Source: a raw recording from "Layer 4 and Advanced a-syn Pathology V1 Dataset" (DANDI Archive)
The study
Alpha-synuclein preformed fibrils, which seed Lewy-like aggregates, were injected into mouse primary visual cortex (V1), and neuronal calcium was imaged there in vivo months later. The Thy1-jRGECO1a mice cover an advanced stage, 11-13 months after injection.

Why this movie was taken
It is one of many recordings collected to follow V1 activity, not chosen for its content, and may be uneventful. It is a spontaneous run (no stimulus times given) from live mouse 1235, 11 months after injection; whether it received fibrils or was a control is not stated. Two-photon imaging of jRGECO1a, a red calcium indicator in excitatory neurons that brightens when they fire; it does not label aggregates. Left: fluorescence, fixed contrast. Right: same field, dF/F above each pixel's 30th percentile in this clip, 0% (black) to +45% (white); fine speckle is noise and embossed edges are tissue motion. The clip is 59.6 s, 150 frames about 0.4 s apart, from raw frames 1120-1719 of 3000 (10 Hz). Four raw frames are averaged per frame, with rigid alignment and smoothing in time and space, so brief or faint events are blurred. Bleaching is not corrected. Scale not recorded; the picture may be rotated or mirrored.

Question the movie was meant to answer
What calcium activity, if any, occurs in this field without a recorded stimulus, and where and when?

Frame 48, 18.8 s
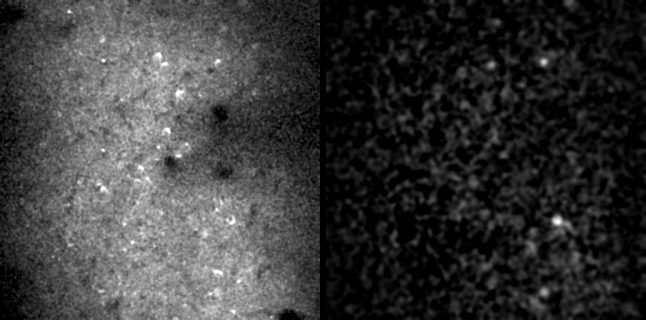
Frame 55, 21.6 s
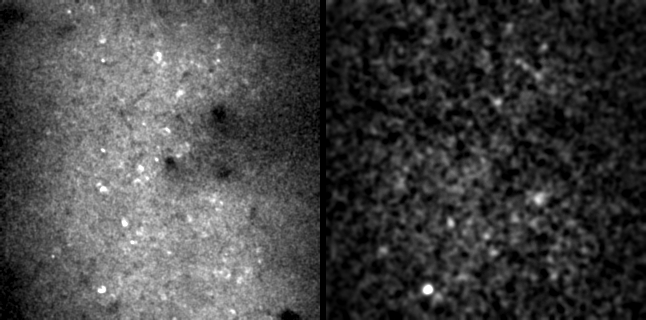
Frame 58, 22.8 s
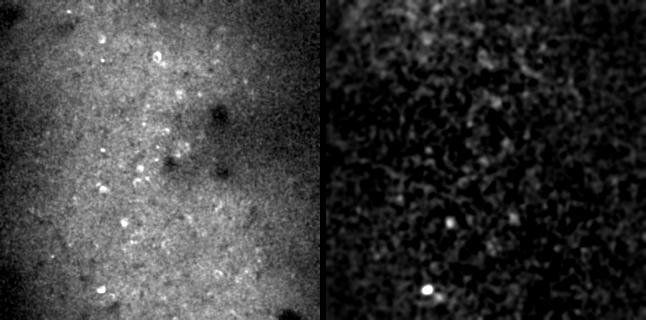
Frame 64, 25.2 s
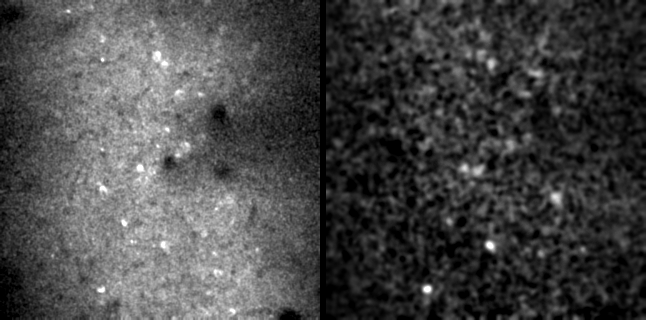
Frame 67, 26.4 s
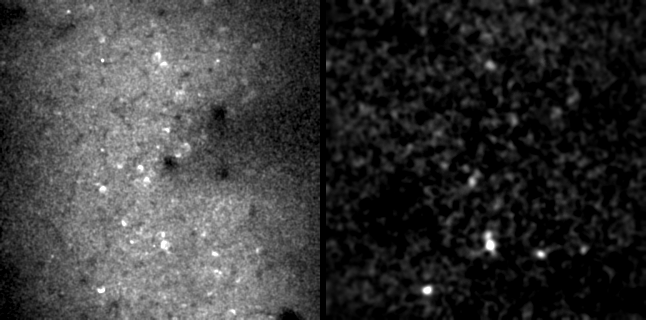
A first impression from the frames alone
A neuron holds an eight-second calcium plateau that outlasts the tissue displacement. Seen: this soma brightens near 20.4 s as the tissue shifts, stays at the dF/F ceiling through two shared events and the quiet gaps between them, is still bright at 28.8 s with the tissue back in place, and is gone by 30.4 s. Known: jRGECO1a halves in well under a second, so one burst cannot give this. Inference: prolonged spiking, a persistent-activity cell, or slow calcium clearance in a stressed cell, with focus gain adding to the early part. It also brightens near 4, 8, 47 and 58.8 s but was only weakly raised in the 36 s shift, so displacement alone does not predict it.

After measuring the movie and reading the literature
Nine-second brightening of one neuron during tissue movement
One neuron in a mouse's visual cortex stayed bright for about nine seconds, but the tissue around it was out of place for nearly the same time, so this is most likely ordinary repeated firing with an uncertain share added by a change of focus.

What could not be tested comes first. There is no z-stack, second colour, behaviour record or 10 Hz raw trace, and the same cell was not found in this mouse's other 11-month run. Focus and calcium can therefore be separated only indirectly, for 1 event in 1 cell.

The brightening is real in the fluorescence panel. One soma near the lower left edge is raised from 20.0 to 29.2 s, and at 8.8 s above half maximum it is the only run of 6 s or more among 206 spots. Its mean rise, 0.276, exceeds that of all 256 other bright spots compared. The flat top is display clipping; beneath it are several humps on a falling trend.

The first reader's key point, that the glow outlasts the tissue displacement, is not established. Dark features such as vessels, which cannot fire, move with it: r is 0.63-0.82 over 12 versions of the index, and the index half-falls at 28.4-29.6 s against 29.2 s for the soma, earlier in only 7 of 12. Six of the cell's 7 rises coincide with displacement peaks.

Focus alone still fits poorly. The soma is nearly dim when the index is highest, at 5.2-7.2 s, and weak near 36 s. At 28.4-28.8 s it exceeds the average of index-matched frames in 12 of 12 versions, by about 2-5 SD, though in 4 of 12 one matched frame is brighter. Component models predict under half the brightness. Against this, a model on two supervised indices, fitted without the event, predicts 0.36 where 0.25 is observed; it extrapolates, and fails badly at 5.2-7.2 s. The calcium share is thus likely but unmeasured.

Slow clearance is unlikely: brightness falls within 0.8-1.2 s after the 4.4 and 8.0 s events and at the end of this one, though more slowly, about 2 s, after 47 s. Thy1-jRGECO1a halves in under 0.2 s, so a long event needs repeated input. That movement or arousal drives both firing and displacement is inference.

Could processing have made it? Averaging four frames and 1-2-1 smoothing blur edges by about 0.4-0.8 s, the same size as the offset difference, and can fuse separate transients, but cannot create 8.8 s. Per-pixel baselining and clipping exaggerate the plateau. Single-plane imaging can produce focus changes. The clip is 600 of 3000 raw frames, so rarity within the run is unknown.

Axial artefacts (PMC7318612) and movement-linked V1 firing (PMC5030095) are known; a fibril study found unchanged kinetics (PMC8643497). No convincing repeat appears in 5 other movies. No source paper was found, and injection status is unknown, so no link to pathology follows.

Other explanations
1) Pure focus artefact, about 22%. For: r 0.63-0.82 with an index that cannot fire; 6 of 7 rises at displacement peaks; soma outline changes from crescent to fuller ring; the leave-one-event-out model over-predicts the event. Against: dim at the largest index; above matched frames at 28.4-28.8 s on average in 12 of 12 versions; 0 of 256 other spots follow the index as closely (r >= 0.73; maximum 0.69) or rise as much; the 59 s rise has no displacement peak. A focus profile that peaks at intermediate displacement is not excluded.
2) Persistent-activity cell independent of movement, about 6%. For: longest of 206 spots. Against: start and end near those of the displacement; humps.
3) Slow calcium clearance or a stressed cell, about 3%. Against: the brightness falls within 0.8-1.2 s after the 4.4 and 8.0 s events and at the end of this one; injection status unknown. The 47 s event falls more slowly, over about 2 s, but also under displacement.
4) Bleaching, splicing or neuropil leak, about 2%: change is reversible, no identical consecutive frames, annulus rises little.

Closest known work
Nearest: PMC7318612 (opened, passages; Ryan et al. 2020): axial shifts of several microns in awake V1 imaging change intensity, and correcting them changed the apparent link to running. Same: signal and displacement confounded. Differs: boutons, labelled vessels and a reference volume; it says larger structures are less affected.
PMC5030095 (opened, passages; Pakan et al. 2016): 28% of V1 excitatory neurons are locomotion-responsive in darkness, 47% with visual stimulation. Same: movement-linked firing of V1 excitatory cells. Differs: running measured, GCaMP6f, no fibrils.
PMC8643497 (opened, passages): after striatal fibril injection, S1 neurons have more frequent and larger transients, also around whisking, with unchanged kinetics. Differs: S1, GCaMP6s; no long plateau in the passages read.
PMC6181368 (opened, passages): Thy1-jRGECO1a half-decay averages 110-180 ms by line.
Left as new: only one cell's unusually long event, in a mouse of unknown injection status; no new principle.

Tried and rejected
Lateral shift alone: residual shifts under 0.5 px without the event's shape. First displacement template (5.2-7.2 s) was inflated by its own noise: r 0.41 with those frames, 0.78 without; replaced by dark-feature templates. Soma shape ratio too noisy as a focus gauge. Global brightness explains little (r 0.28). Leave-one-event-out model on two supervised indices went against the calcium reading but extrapolates and fails elsewhere. Tracking the cell into the other same-mouse movie failed. Searches on cortical calcium plateaus and on synuclein-linked prolonged calcium gave no direct match.

